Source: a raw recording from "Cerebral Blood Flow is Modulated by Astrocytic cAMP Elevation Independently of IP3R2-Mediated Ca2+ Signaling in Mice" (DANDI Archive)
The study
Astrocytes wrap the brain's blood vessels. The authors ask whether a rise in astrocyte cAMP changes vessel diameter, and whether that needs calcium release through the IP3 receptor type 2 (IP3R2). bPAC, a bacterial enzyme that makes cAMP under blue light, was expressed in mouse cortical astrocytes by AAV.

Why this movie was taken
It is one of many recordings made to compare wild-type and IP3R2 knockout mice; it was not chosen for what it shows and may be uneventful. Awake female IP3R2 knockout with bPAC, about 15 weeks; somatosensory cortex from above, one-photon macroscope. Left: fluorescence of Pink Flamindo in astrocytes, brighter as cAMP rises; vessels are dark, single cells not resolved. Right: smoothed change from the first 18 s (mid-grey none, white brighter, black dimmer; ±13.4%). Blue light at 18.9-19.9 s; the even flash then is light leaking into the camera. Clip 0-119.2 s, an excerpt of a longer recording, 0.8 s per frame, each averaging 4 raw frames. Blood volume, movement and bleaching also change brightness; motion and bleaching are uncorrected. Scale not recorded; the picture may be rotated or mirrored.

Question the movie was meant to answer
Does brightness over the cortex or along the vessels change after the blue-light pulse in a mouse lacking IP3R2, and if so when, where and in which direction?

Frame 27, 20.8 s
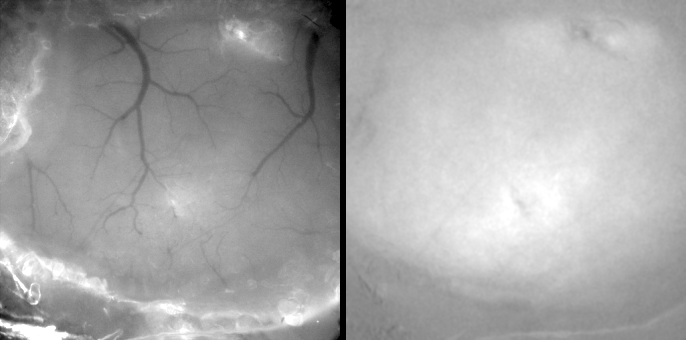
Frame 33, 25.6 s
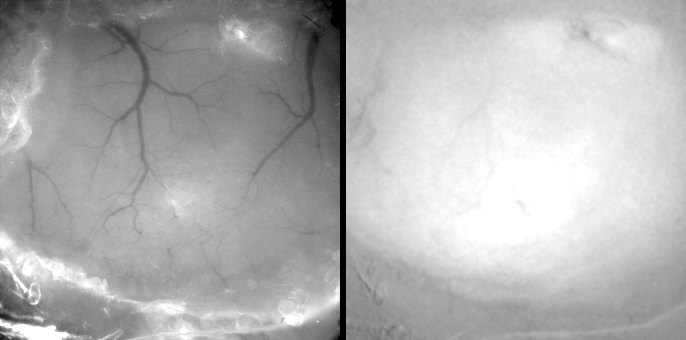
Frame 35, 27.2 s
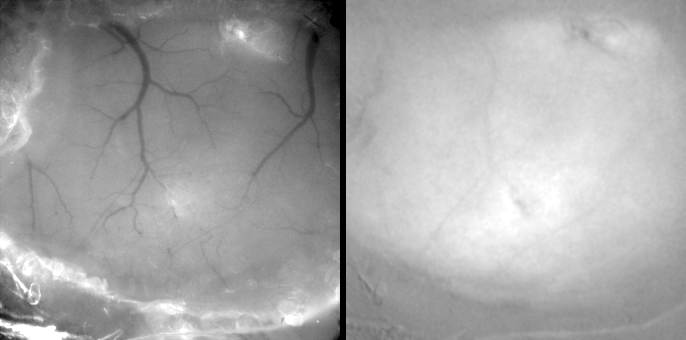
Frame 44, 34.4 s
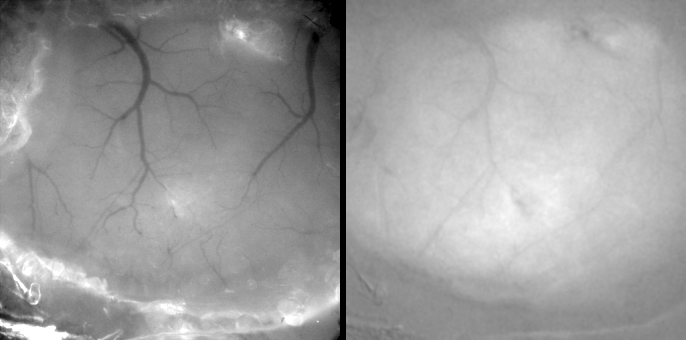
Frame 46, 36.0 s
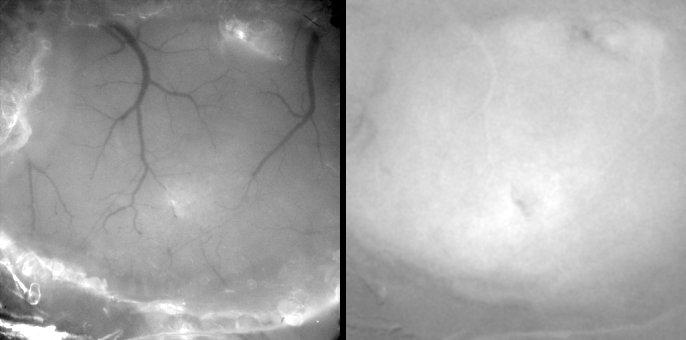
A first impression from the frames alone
Thin dark lines with no matching dark vein appear within about 1 s of the pulse and wax out of step with the venous trees. Seen: the lines are absent from the change map before the pulse. They are faint at 20.8 s and clear at 23.2-34.4 s, nearly gone at 36.0-36.8 s, and distinct again at 45.6 and 54.4-55.2 s, when the left tree is weakening. The left tree becomes clearly dark only from about 29 s. Established: arterioles carry oxygenated blood that absorbs little red light, so they can be nearly invisible in the raw image yet appear when they widen. Strong light alone can dilate arterioles in animals without any opsin. Inference: arteriolar filling may come first and changed venous blood later, without IP3R2. This would be a faster candidate vascular response than the trunk darkening. Weaker sensor gain over these vessels could explain their early appearance, but less easily their later return while the sensor gain falls.

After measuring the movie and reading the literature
Near-invisible brain arteries briefly show up as dark lines
Two thin lines, nearly invisible in the raw picture of one mouse's cortex, darken slightly after a blue-light pulse but also on their own without one, so they are most likely small surface arteries whose width varies; how much the pulse widened them, and why, is not settled by these movies.

Surface arteries are easily missed in red-fluorescence pictures of the cortex, because oxygen-rich blood absorbs little red light; the conspicuous dark trees here are mostly veins (established knowledge; vessel identity here is inferred). The first reader saw two thin lines in the change map, off the dark trees, and suggested arterioles filling soon after the pulse.

The weakest point comes first. The cortex brightens unevenly after the pulse, so any path drawn along dark pixels looks dark. Against paths routed in that same way, the lines are only borderline at frames 27-28 (-0.46 and -0.39 points, null about -0.24, p 0.05 each) and not significant in the repeat on the same mouse. Across the five other movies, 2 of 5 pass this test; the wild type does not. An easier null had suggested 5 of 5, which I withdraw.

That the lines are vessels rests on better ground. In 4 of 4 pulse-free windows, from two recordings of one mouse, both lines dip together more than any of 60 shifted copies. In 2 of those 4 deepest dips all three measured veins brighten; in 2 they are mixed. Movement is small and correcting it changes little. Line A also runs on past the venous fork. These traits fit arterioles whose width fluctuates. They also show that the lines were not absent before the pulse: both darken at 3.2-4.8 s.

Uneven sensor gain remains a serious rival for the post-pulse part. It explains 61% and 73% of the lines' variance in the main movie. It does not explain the repeat, where contrast returns to zero while the cAMP signal is still 8-9%, nor the pulse-free dips. A mixture of gain and widening is likely.

Cause and mechanism are untested. No diameter, oxygenation or opsin-free control exists here. The nearest known work, in awake mice under blue light through thinned skull, found about 10 s of arteriole dilation with and without the opsin (PMC10487464); light alone dilates naive arterioles (PMC5290324). A prompt response would need no cAMP. An artery-before-vein order did not hold across both trials, and no wild-type comparison is possible.

The source paper could not be opened; its title already claims flow modulation without IP3R2. What remains is modest: in one mouse, faint arteriole-like lines can be read from, and contaminate, the cAMP recording. Plasma-label diameter scans and light-only controls would decide the rest.

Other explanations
(1) Patchy or weaker sensor gain as the main source of the post-pulse darkening: about 30%. For: good linear fit to tissue signal in main and most other movies; immediate step; routed background paths alone reach -0.23 to -0.28. Against: contrast returns to zero at high gain in the repeat, and dips occur with no gain. It cannot explain the pulse-free dips.
(2) Movement of tissue or neighbouring vein: about 4%. Motion at most 0.14 px in the main movie, correction changes little. The repeat's frame 113 dip follows a 0.8 px excursion at frame 109; it survives correction, but is the weaker for it. Main frame 6 has no such excursion.
(3) Skull, dura or surface feature: about 3%; a fixed feature would not dip and recover without gain.
(4) Low-contrast small veins: about 10%; against, mostly opposite sign to the dark trees.
(5) If widening, its cause: arousal or seen light, direct photodilation, or bPAC/cAMP, not separable. Awake opsin-free controls dilate by 17.9% over 10 s (PMC10487464).

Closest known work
Nearest: PMC10487464 (opened). Similar thinned-skull macroscope preparation, awake mice, blue LED on cortex; arterioles dilate for about 10 s in Opto-alpha1AR mice (14.5%) and equally in controls (17.9%), attributed to seeing the light. Differs: plasma label with diameters, Gq not cAMP. Left as new: only that faint arteriole-like lines can be picked up in the red cAMP sensor recording itself, in one mouse.
PMC5290324 (opened): blue light alone dilates surface arterioles, not veins, in naive mice; stronger focal light, no bPAC.
PMC4468581 (opened): ChR2 in astrocytes raises flow, onset 0.7+-0.7 s; laser speckle, anaesthetised.
PMC7481125 (opened): awake pial arteries peak 1.3-2 s after a 0.3 s whisker stimulus; no light actuator.
PMC12119086 (opened): vessel dilation occludes fluorescence in widefield and two-photon imaging; same optical mechanism, GFP.
PMC5544736 (opened): Pink Flamindo alone changes little with blue light.
PMC9780254 (opened): whisker-evoked arteriole dilation in awake mice; different driver.

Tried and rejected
Rigid-shift null for the post-pulse lines: rejected as too easy, because the traces were chosen on the patchy post-pulse map; replaced by routed null paths. Routed nulls may snap onto real vessels, so they are conservative.
Claim of 5 of 5 repeats: withdrawn, now 2 of 5.
Gain-only model: fits the main movie but not the repeat or the pulse-free dips.
Lag analysis: the pattern differs between the two trials, no order claimed.
Projection, averaging, excerpt: the change map is smoothed, but the left panel gives the same values, so smoothing did not make the lines. Averaging four raw frames limits onset to 0.8 s steps. Normalising to the first 18 s forces zero mean there and so helped make the lines look absent before the pulse. Excerpting a longer recording cannot create them. Frames 25-26 were not used for onset: frame 25 saturates the map and the leak darkens veins too.
A check failed on a missing module. Lines in the four other animals were picked by eye before testing.

